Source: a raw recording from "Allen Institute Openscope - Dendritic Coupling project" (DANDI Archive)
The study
Awake head-fixed mice, free to run on a wheel, watch Gabor-patch sequences or natural movies while two depths of a visual cortical area are imaged together. After habituation, the patterns are violated in later sessions. The collection was made to ask whether coupling between apical dendrites and cell bodies depends on how well visual input matches predictions.

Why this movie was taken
It is one recording of many, not chosen for what it shows, so it may be uneventful. Female mouse 621602 (Rbp4-Cre;Camk2a-tTA;Ai93, 168 days old), anteromedial visual area; two-photon GCaMP6f in layer 5 pyramidal neurons, brighter when calcium rises with activity. Left: nominal depth 7 µm, aimed at apical dendrites. Right: 307 µm, aimed at cell bodies. Bright cells can ghost at the same spot in the other panel. Clip 0 to 42.55 s, 160 frames, each averaging 3 raw frames (11.2 Hz); motion-corrected and denoised by the authors; fixed contrast per panel, gamma 0.7; scale not recorded. Movies: 'worms' forward 0.8-9.8 s; 'Touch of Evil' forward then reversed 10.8-19.8 s; 'worms' reversed then forward 20.8-29.8 s; 'worms' reversed 30.8-39.8 s; 'Touch of Evil' forward from 40.8 s; blank screen between. Running speed is near zero, with a mean of 2 cm/s at about 4.3-6.4 s.

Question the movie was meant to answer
Does activity in either plane change during the clip, where and when, and does it relate to movie onsets, reversals or the other plane?

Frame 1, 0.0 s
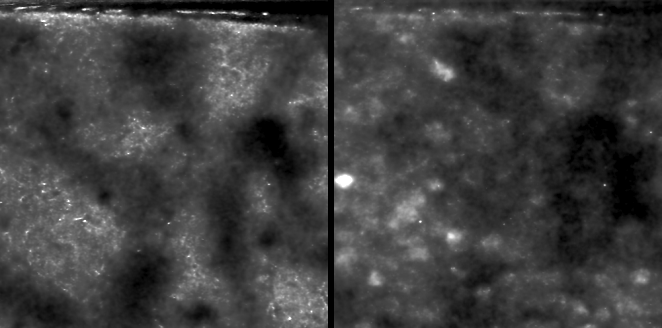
Layer 5 pyramidal neurons are being watched at two ends of the same cell type. Their somata lie deep and integrate mainly feedforward and local input. Each sends an apical trunk up to layer 1, where its tuft receives feedback from higher areas. In other work, tuft calcium spikes coinciding with somatic firing drive bursts, so the tuft is a candidate site for comparing prediction with input. The experiment probes whether that coupling shifts when familiar movies are reversed. The planes sample the population, and nothing here traces a tuft to its own soma.

At this moment the screen is blank, 0.8 s before "worms", so this is a spontaneous baseline. In the superficial plane, GCaMP6f fills fine puncta and short processes, as expected of densely packed tuft branches, clustered in patches between dark areas that are probably shadows of surface vessels. In the deep plane, most somata are dim and blurred into neuropil, while one cell at the edge of the field is saturated and a few others stand out moderately. That bright cell has no equally bright partner in the superficial plane. It may be firing, or have high resting calcium or strong expression; one frame cannot separate these.

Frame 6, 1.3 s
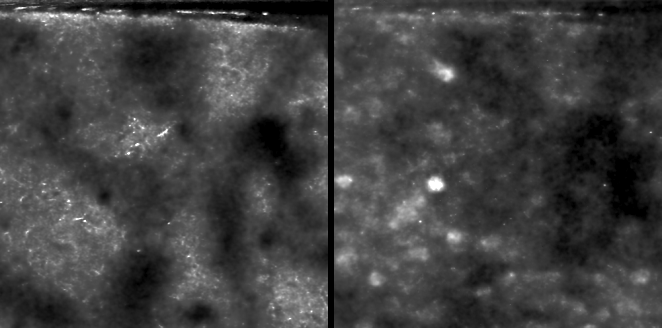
One layer 5 soma in the deep plane fires just after "worms" begins at 0.8 s. It is dim at 0.8 s, strongly bright by 1.1 s and still bright at 1.3 s, a fast GCaMP6f rise that probably reflects a burst of spikes. In the same interval a short tuft branch and nearby puncta in one superficial patch light up, then partly fade by 1.3 s while the soma stays high. Thin dendrites often clear calcium faster than somata, which could explain this. The two signals lie at different positions in their planes, so neither is a ghost of the other. They could belong to one neuron, through back-propagating spikes or a tuft spike, or to two driven together.

The edge cell dims from before onset through 1.1 s, so its brightness was largely a spontaneous transient. Most other somata stay steady. With one onset, a visual response cannot be told from coincidental firing.

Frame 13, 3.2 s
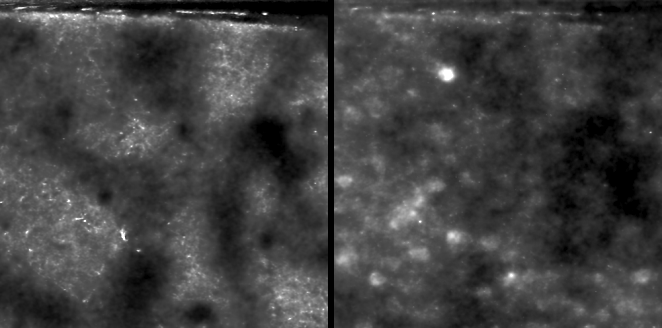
The layer 5 neurons fire one after another during "worms" rather than as a synchronized group. The soma that fired just after onset loses most of its GCaMP6f signal by 1.9 s, as expected after a brief burst. Meanwhile a second soma, moderately bright at 1.3 s, rises sharply by 1.6 s, saturates through about 2.1 s and is still bright at 3.2 s, suggesting longer or stronger firing.

The tufts are active too, in short local episodes. The earlier branch fades, a small spot appears briefly as the second soma rises, and several segments in another patch flash at 2.1 s, just as a soma at the edge of the deep plane brightens. A different branch lights up from 2.9 s. It overlies a deep soma that stays steady, so it is not a ghost. These coincidences could mean coupling, but with so many cells sampled, chance is equally plausible. Responses staggered over two seconds could reflect movie content or spontaneous firing; only repeats could separate them.

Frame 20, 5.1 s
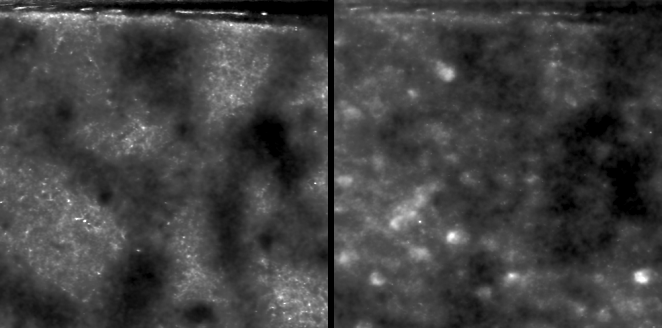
The activity passes to other layer 5 neurons as "worms" continues. The soma still bright at 3.2 s is already past its peak and dims steadily, keeping about a quarter of its rise at 3.7 s and reaching its starting level by 5.1 s. This slow fall over about three seconds suggests firing that tapers while calcium is cleared. A compact deep-plane spot peaks briefly at 3.5 s; it could be a small part of a soma or a trunk in cross-section. Another soma along the same side of the field brightens gradually from about 4 s and saturates by 5.1 s, suggesting sparse firing that became a stronger burst.

The tuft branch that lit up at 2.9 s fades through 3.5 s and is gone by 3.7 s, while the fading soma is still above its baseline. No comparably strong tuft event accompanies the new somatic burst, so either its tuft lies outside the imaged plane or its spikes raised little calcium there. In primary visual cortex, about 40% of layer 5 somatic events fade out before reaching the tuft (PMC6974354). The burst accompanies slight running, which, like movie content or chance, could explain it.

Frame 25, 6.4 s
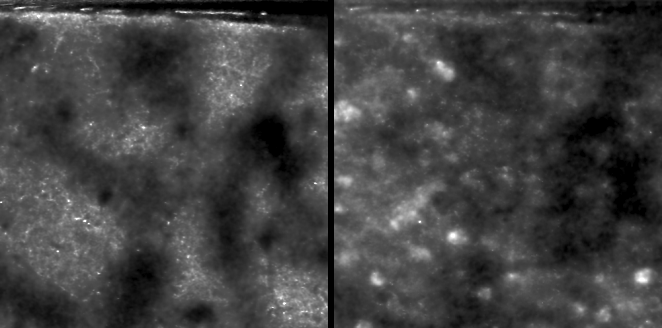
The layer 5 population keeps handing activity from cell to cell in mid-"worms", with no onset or reversal to trigger it. The soma that saturated at 5.1 s peaks at 5.4 s, loses about half of its rise by 5.9 s and climbs again by 6.4 s, so it probably fires a second burst before calcium from the first is cleared. At the opposite edge, a broad, grainy patch, perhaps a soma with adjoining processes, brightens from 5.9 to 6.4 s, and the diffuse signal around it rises with it. One part of an elongated pair of somata rises only at 6.4 s. Its partner, the soma that fired strongly at 1.6-3.2 s, stays at baseline. Fine deep puncta, probably thin dendrites or axonal boutons, appear from 6.2 s.

In the superficial plane, a thin tuft process lights up at 5.6-5.9 s and fades by 6.2 s, when a neighbouring spot flares and then weakens. These tuft events lead the edge patch by a few hundred milliseconds at most and lie at different positions, so ghosting is unlikely, but a shared neuron is unproven. Slight running overlaps all of this, so arousal or small tissue movement could contribute.

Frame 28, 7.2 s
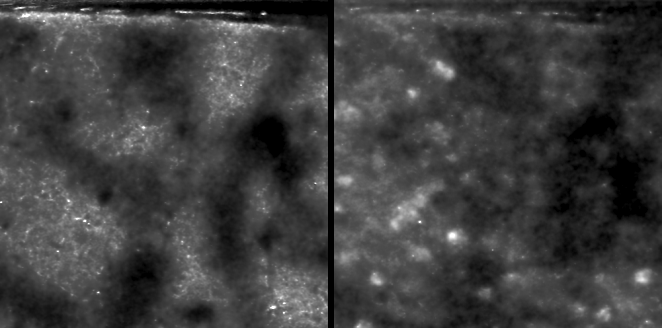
The layer 5 neurons are mostly settling, as calcium clears after the last brief events. In the elongated deep pair, the part that rose at 6.4 s peaks at 6.7 s and falls back by 7.0 s, while its partner stays nearly steady. That difference suggests two abutting cells, or a soma beside a small process, with only one having a short burst, probably of few spikes. The broad edge patch decays gradually through 7.2 s, and most of the fine deep puncta have faded by 7.0 s. This decline follows the end of slight running, so lower arousal could contribute, as could small tissue movement or simple indicator decay.

In the tufts, the spot that flared earlier has dimmed by 6.7 s. A different short segment lights up at 7.0 s and is gone by 7.2 s, while a spot in a distant patch brightens. No deep soma starts a clear new burst alongside these, so they could be local dendritic events or involve cells whose somata lie outside the field.

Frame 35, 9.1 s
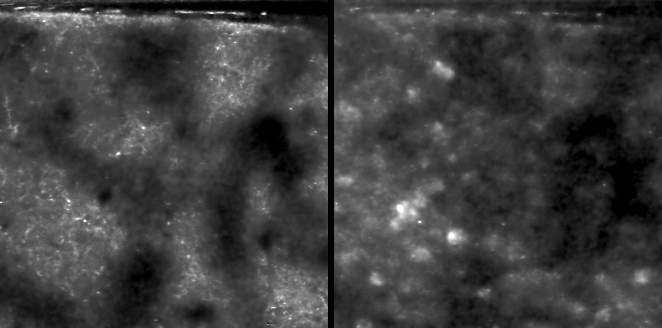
The layer 5 neurons produce a fresh burst in both planes while "worms" continues and running has stopped. One soma of the elongated deep pair, near its pre-burst level at 7.5 s, saturates by 7.8 s, stays high at 8.0 s, keeps about half of its rise at 8.6 s and is back by 9.1 s; its partner rises much less. A compact neighbour, already climbing slowly since about 6 s, peaks clearly at 8.0 s and falls with it. Several short superficial segments also light up at 7.8 s and fade by 8.6 s, the clearest match between planes so far. One lies almost over the soma. Ghosting is an unlikely explanation for it, because earlier saturated somata left no superficial trace at their positions. Back-propagating spikes, a tuft spike or shared input could all explain the match; at this sampling, order cannot be resolved.

A tuft process at the field edge begins to brighten faintly from 7.8 s and persists to 9.1 s, outlasting that burst, so it probably belongs to another neuron. Within a cluster of abutting cells, well away from the grainy edge patch, one small spot rises at 8.8 s and saturates at 9.1 s, as two tuft spots brighten elsewhere. Neither burst coincides with an onset or reversal.

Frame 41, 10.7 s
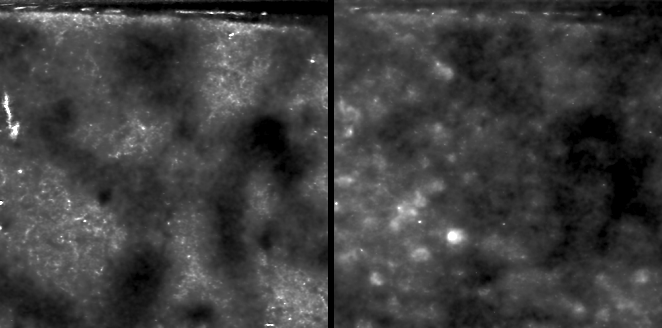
A tuft branch at the field edge takes over as the strongest activity, with no comparable somatic burst. The process already faintly lit at 9.1 s gains GCaMP6f signal from 9.4 s, is strongly bright by 9.9 s, eases by 10.4 s and surges at 10.7 s. Calcium rises along its whole visible length, suggesting a branch-wide event renewed by fresh input, perhaps a dendritic spike or back-propagating spikes. A spot in the neighbouring patch rises, dips and recovers in step with it, so it could belong to the same neuron. In primary visual cortex nearly every layer 5 tuft event has a somatic partner (PMC6974354), so this branch's soma probably lies outside the imaged field. The weak deep signal at the branch's position at 10.7 s is probably ghosting.

The branch starts rising before "worms" ends at 9.8 s, so the offset did not start it. The later surge lies at the edge of the 10.8 s onset, leaving little time for a visual response.

Meanwhile the spot in the deep cluster declines slowly, still holding more than half of its rise at 9.6 s and about a third at 10.7 s, slower than it rose. A separate bright soma stays active.

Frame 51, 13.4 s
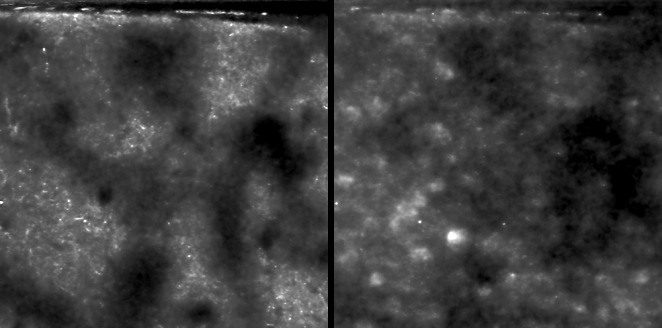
A layer 5 soma that was already active fires a strong burst just after "Touch of Evil" begins at 10.8 s. It is near saturation by 11.0 s, about 0.2 s after onset, and stays there to 11.5 s. Its GCaMP6f signal then declines over about two seconds to near its 10.7 s level, consistent with a brief intense burst followed by calcium clearance. The soma that fired just after the first "worms" onset also rises slightly and briefly at 11.0 s. Most other deep somata stay nearly steady, so the population does not respond together.

The tufts join more widely than the somata. Short segments in at least three separate superficial patches light up at 11.0-11.2 s, the most widespread tuft rise so far, and have mostly faded by 11.5 s, while the soma remains saturated. None overlies the soma, so ghosting does not explain them. They could be branches of its spreading tuft, invaded by back-propagating or dendritic spikes, or tufts of other neurons sharing its input. The timing fits an onset response, but one presentation cannot exclude coincidence.

The edge branch is still bright at 11.0 s and then fades steadily, so the movie does not sustain its earlier surge. A small, separate tuft spot is lit by 12.6 s and persists, without a comparable somatic burst.

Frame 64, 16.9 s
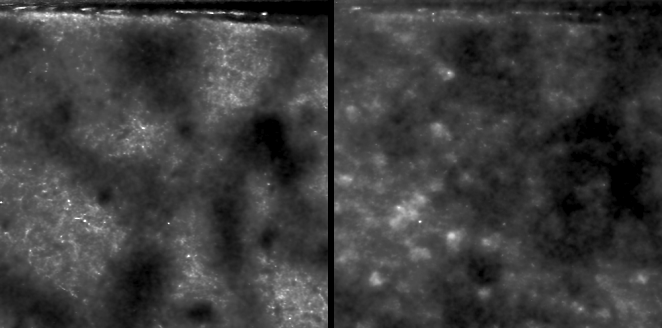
A second layer 5 soma fires one brief burst while the earlier bright soma winds down. The second is only slightly raised at 13.9 s, strongly bright at 14.2-14.5 s with a saturated core, and nearly back by 15.0 s, as expected of a short spike burst followed by fast GCaMP6f decay. The first dims gradually from 13.9 to 16.9 s, slower than clearance after one burst usually allows, so its firing probably tapers. Most other somata are steady, though one compact spot within the deep cluster of abutting cells, the same spot that saturated at 9.1 s, brightens modestly and peaks at 15.8 s.

No comparably strong tuft event accompanies the second soma's burst, so its tuft may lie outside the plane or receive little of the signal. The edge branch has faded by 14.5 s. The tufts are otherwise quiet: one punctum flashes within a single frame at 16.1 s, without a new somatic burst.

If the reversal falls near the clip's midpoint, about 15.3 s, the burst precedes it and neither plane shows a population response after it.

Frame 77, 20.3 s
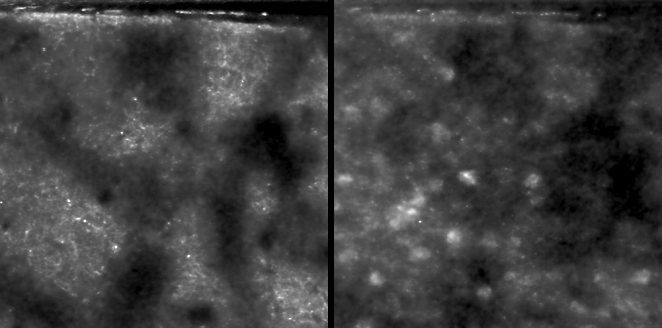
Layer 5 activity rises across the deep plane shortly after "Touch of Evil" ends at 19.8 s, ending a mostly quiet stretch. Before that, the soma that fired at 14.5 s fires again. It is raised at 17.9 s, peaks higher than before at 18.2 s and is nearly back by 18.7 s, probably another short spike burst. By 20.3 s a soma that was faint at 19.8 s is strongly bright. A second, already slightly raised from 18.7 s with a faint ring around a darker centre, as expected when GCaMP6f is excluded from the nucleus, brightens clearly. About ten sites rise together, including part of the deep cluster. The diffuse neuropil brightens in every part of the field, so many processes probably gain calcium at once.

This is the clearest group response so far, and it fits an offset response to the screen going blank. Shared spontaneous drive is equally possible from one offset, and running stays near zero, so locomotion is an unlikely cause.

In the tufts, a few separate puncta also brighten by 20.3 s at positions away from the two brightest somata, so ghosting is unlikely. No whole branch lights up, and the order of somatic and tuft events is unresolved.

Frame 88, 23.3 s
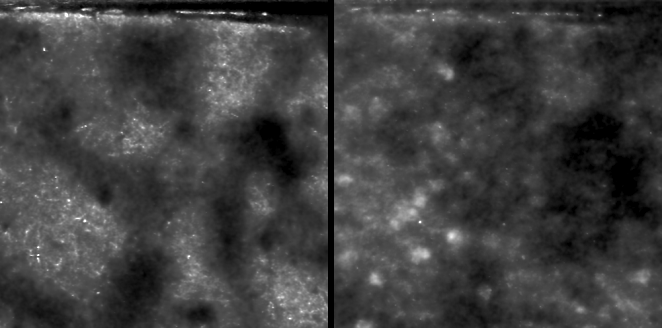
The group burst that followed the end of "Touch of Evil" is over quickly, and the start of reversed "worms" at 20.8 s does not renew it. The two strongest somata have lost most of their GCaMP6f signal by 20.9 s and stay dim, as expected of a few spikes followed by fast calcium clearance. A shared event this short fits a transient offset response or a brief spontaneous volley.

After onset the deep plane is mostly steady. One already bright soma stays high throughout, suggesting ongoing firing or high resting calcium. Then two somata become active nearly together: one at the field edge peaks at 22.7-23.0 s and is weaker by 23.3 s, and one nearer the bright soma rises less, peaks at 23.0 s and is still raised at 23.3 s. The neuropil also brightens slightly around 22.7 s. All this comes about two seconds after onset, so movie content or spontaneous firing is likelier than an onset response.

In the tufts, several separate puncta flash at 21.9-22.2 s, one of them strongly, and fade by 23.0 s. They precede the paired somatic rise and lie elsewhere, so they neither ghost it nor mark it as coupled. A small cluster in another patch brightens from 22.5 s and is stronger at 23.3 s.

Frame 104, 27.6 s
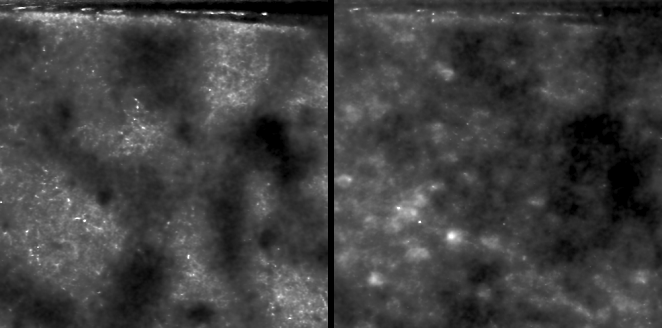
The superficial tufts produce the strongest event of this stretch, a brief local one. Several short branch segments in one patch, some already faintly lit, brighten sharply between 24.9 and 25.2 s, peak at 25.4 s and are back near their earlier level by 26.2 s. A process in the neighbouring patch lights up at the same time and also fades, so shared input or two branches of one neuron is possible.

In the deep plane, the soma that has stayed bright rises only slightly by 25.4 s, eases, then peaks at 26.8-27.0 s and is still high at 27.6 s, probably renewed firing on top of an ongoing high signal. Its larger peak comes without a comparable tuft flash, so these tufts and this soma are not tightly locked. No other deep soma bursts with the flash, so its somata may lie outside the field. A new short chain of tuft puncta appears at 27.0-27.3 s and is still lit at 27.6 s.

If the reversed-to-forward switch falls near 25.3 s, most of the tuft rise has already happened by then, so the switch cannot have started it. The deep population does not respond as a group.

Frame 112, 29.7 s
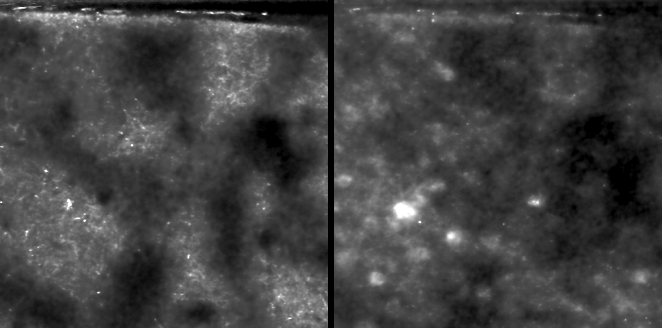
One layer 5 soma in a cluster of abutting cells fires the strongest burst of this stretch just before "worms" ends. Its GCaMP6f signal drifts up slightly to 28.9 s, is clearly raised by 29.4 s and saturated by 29.7 s, a climb that suggests sustained or repeated spiking, while its neighbours in the cluster rise little. It occupies the place of the small spot that saturated at 9.1 s, so the same cell may be firing again, now filling a whole soma. A smaller soma farther across the field climbs from about 28 s and is bright by 29.7 s. Both begin before the 29.8 s offset, so neither is an offset response. The diffuse background in both planes also climbs slowly over these seconds, which could reflect a gradual change in shared drive or brain state, or a small change in depth.

A short tuft segment brightens with the burst and peaks at 29.7 s, almost at the burst soma's own position. Other saturated somata have left no superficial trace, so this is probably real dendritic calcium rather than a ghost.

Other tuft activity comes apart from the burst: the chain seen at 27.6 s fades by 28.4 s, and a nearby spot lit at 28.4-28.6 s weakens by 29.7 s. The persistently bright soma stays high.

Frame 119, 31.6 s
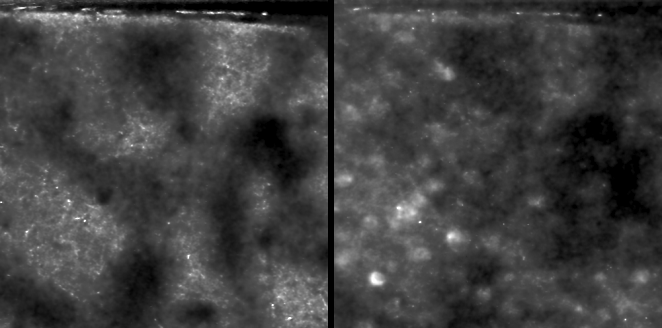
A second layer 5 soma fires a strong burst just after the screen goes blank at 29.8 s, as the cluster soma's burst ends. The second is slightly raised at 30.0 s, saturates by 30.2 s and stays high to 30.5 s. It then declines through 31.6 s but remains above its earlier level, as expected after a short spike burst. A soma far across the field flashes more weakly at the same moment, and a neighbour at the field edge rises a little. The timing suits an offset response, but this is a few cells rather than a group response. The background passes its peak at 30.0 s and falls, and chance remains possible.

Several tuft segments in two superficial patches brighten at 30.2-30.8 s and mostly fade by 31.3 s, faster than the soma. The clearest lie away from its position, so ghosting does not explain them. They may be invaded branches of its tuft or dendrites sharing its input.

The tuft segment at the cluster soma's position loses most of its signal by 30.2 s, while that soma is still bright, which also argues against a ghost. A small deep site flares at 30.8-31.0 s, just as reversed "worms" begins. That is almost too early for a visual response, and no other clear burst follows by 31.6 s.

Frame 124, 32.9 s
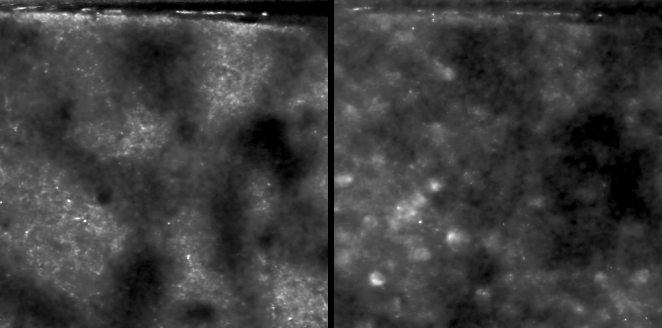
The layer 5 population stays mostly steady about two seconds into reversed "worms", until one soma beside the deep-plane cluster becomes active. It lies where the soma fired just after the first "worms" onset at 1.1 s, so the same neuron is probably active again, more weakly. It is flat through 32.4 s, slightly raised at 32.6 s and clearly brighter by 32.9 s. This modest rise suggests a few spikes, and the abutting cluster does not rise with it. It begins about 1.8 s after the 30.8 s onset, far later than in the first "worms", so movie content or spontaneous firing is likelier than a fixed onset response.

The brightest soma dims gradually, leaving a brighter rim around a darker centre, as expected when calcium falls in a cell whose nucleus excludes GCaMP6f. An elongated soma farther away also fades. Both probably reflect calcium clearance after earlier firing.

The tufts produce no strong branch event. A few short segments weaken while scattered puncta brighten slightly, and none overlies the newly active soma, so its activity has no clear partner in the superficial plane.

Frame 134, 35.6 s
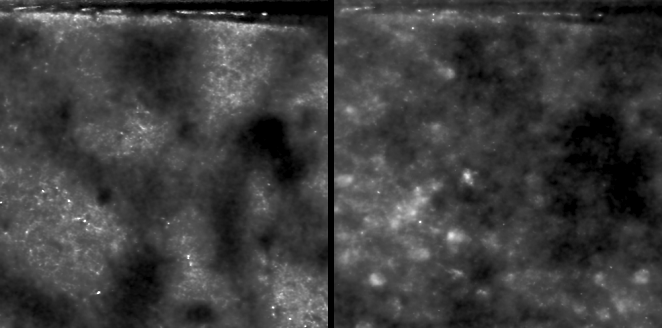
The deep plane quiets and then brightens almost everywhere at once in mid-reversed "worms". The soma that rose at 32.9 s has lost most of its GCaMP6f signal by 33.5 s, and the diffuse neuropil sinks to its lowest level of the recording so far by about 35 s. From 35.3 s the neuropil rises across the whole field and by 35.6 s more than twenty separate sites are brighter, with none clearly dimmer. This one-sided, field-wide change points to many layer 5 processes gaining calcium together, although a small depth shift cannot be excluded. It comes nearly five seconds after onset with no running, so shared internal drive, such as a brief rise in arousal, or movie content is likelier than an onset response.

The strongest site has a ragged outline and stands where a soma joined the group response at 20.3 s, so the same cell probably takes part in both. It barely changes until 35.3 s and is bright by 35.6 s. A thin process farther off lights up with it.

The superficial plane brightens only slightly. One tuft spot at the edge of a patch appears by 34.8 s and strengthens by 35.6 s. It precedes the deep event and lies elsewhere, so it is neither a ghost nor clearly coupled. The persistently bright soma barely changes.

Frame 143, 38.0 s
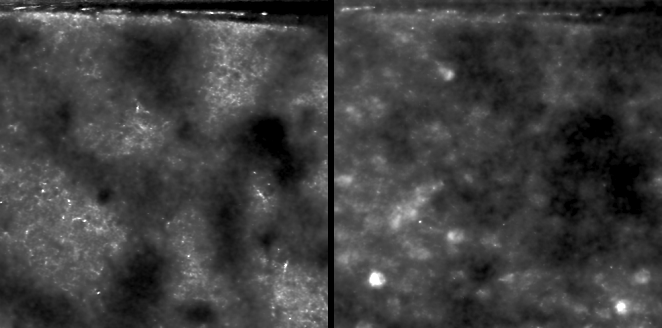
Two widely separated layer 5 somata fire strong bursts together late in reversed "worms", after the field-wide rise has subsided. Both are flat through 37.5 s, bright by 37.7 s and saturated at 38.0 s, suggesting a rapid volley of spikes in each. They are the two cells that brightened together at 30.2 s, one strongly and one weakly, so the pairing has now occurred twice and may reflect shared input. Most other somata barely change. The event comes about seven seconds after onset and before the 39.8 s offset, so neither transition explains it.

Several tuft segments in two superficial patches also brighten by 38.0 s. They do not overlie either soma, so ghosting is unlikely; they could be invaded branches of these neurons or dendrites sharing their input, and the order is unresolved.

Earlier, the deep neuropil peaks at 35.9 s and declines by 36.7 s. The ragged deep spot loses most of its signal by 36.4 s, and a compact site that also flashed at 3.5 s flares at 35.9 s and fades. The soma that saturated at 5.1 s rises modestly and peaks at 36.4 s, when a few tuft puncta flash elsewhere. Clearance within half a second does not mark the ragged spot as a dendrite, since whole somata in this field have cleared as fast.

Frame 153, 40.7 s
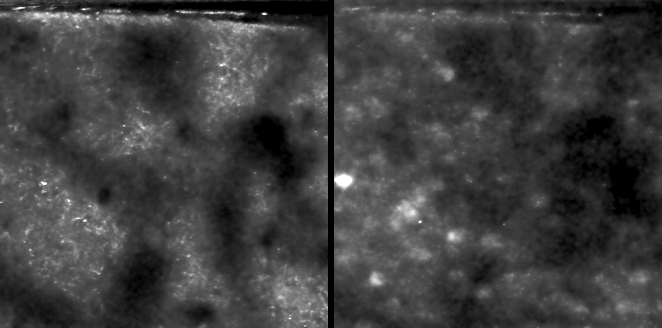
The paired burst is brief, and a different layer 5 soma then fires strongly while the screen is blank. Both paired somata lose most of their GCaMP6f signal by 38.5 s, and the accompanying tuft segments fade too. The newly firing soma, at the field edge, is the one that was saturated when the recording began. It is flat through 40.1 s, rising by 40.4 s and saturated by 40.7 s, suggesting a rapid spike volley and showing that its early brightness was activity rather than strong expression. It comes just before "Touch of Evil" at 40.8 s, so that onset did not cause it. A delayed response to the 39.8 s offset, or spontaneous firing, is possible. A small tuft spot brightens in step with it at a different position, but coupling is unproven. One soma in the deep cluster rises gradually from 39.6 s, before the offset.

Late in "worms", at 39.3 s, tuft segments in two places flash together, as a ragged deep site and a second small deep site light up. Both deep sites peak at 39.3-39.6 s and fade by about 40 s, probably small processes. One segment nearly overlies the ragged site, but strong tuft flashes elsewhere leave only weak deep traces, so ghosting can account for little of it.

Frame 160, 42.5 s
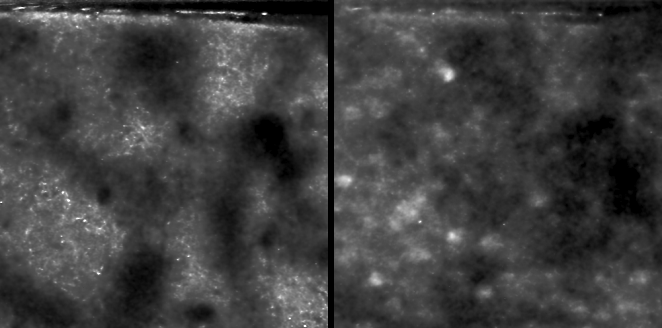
The edge soma's burst ends, and a small set of other layer 5 neurons fires about a second into "Touch of Evil". The edge soma stays near saturation at 40.9 s, then loses most of its excess GCaMP6f signal by 41.7 s, as calcium clears after a volley. A soma across the field, the one that fired strongly at 1.6-3.2 s in the first "worms", is flat through 41.2 s, slightly raised at 41.7 s, peaks at 42.0-42.3 s and eases by 42.5 s. It is therefore not tied to one movie. A few smaller deep sites also brighten at 42.0 s and then fade. Most neighbours stay steady.

A tuft spot rises by 41.7 s, peaks at 42.0-42.3 s and fades, and a few other segments brighten around then. They lie away from the brightest soma, so ghosting is unlikely, but shared input and chance remain alternatives to coupling.

The soma that burst about 0.2 s after this movie's onset at 10.8 s does not rise at all here, and no other soma starts a strong burst by 41.2 s. That failure to repeat weakens the onset-response reading, although two presentations cannot exclude a variable response.

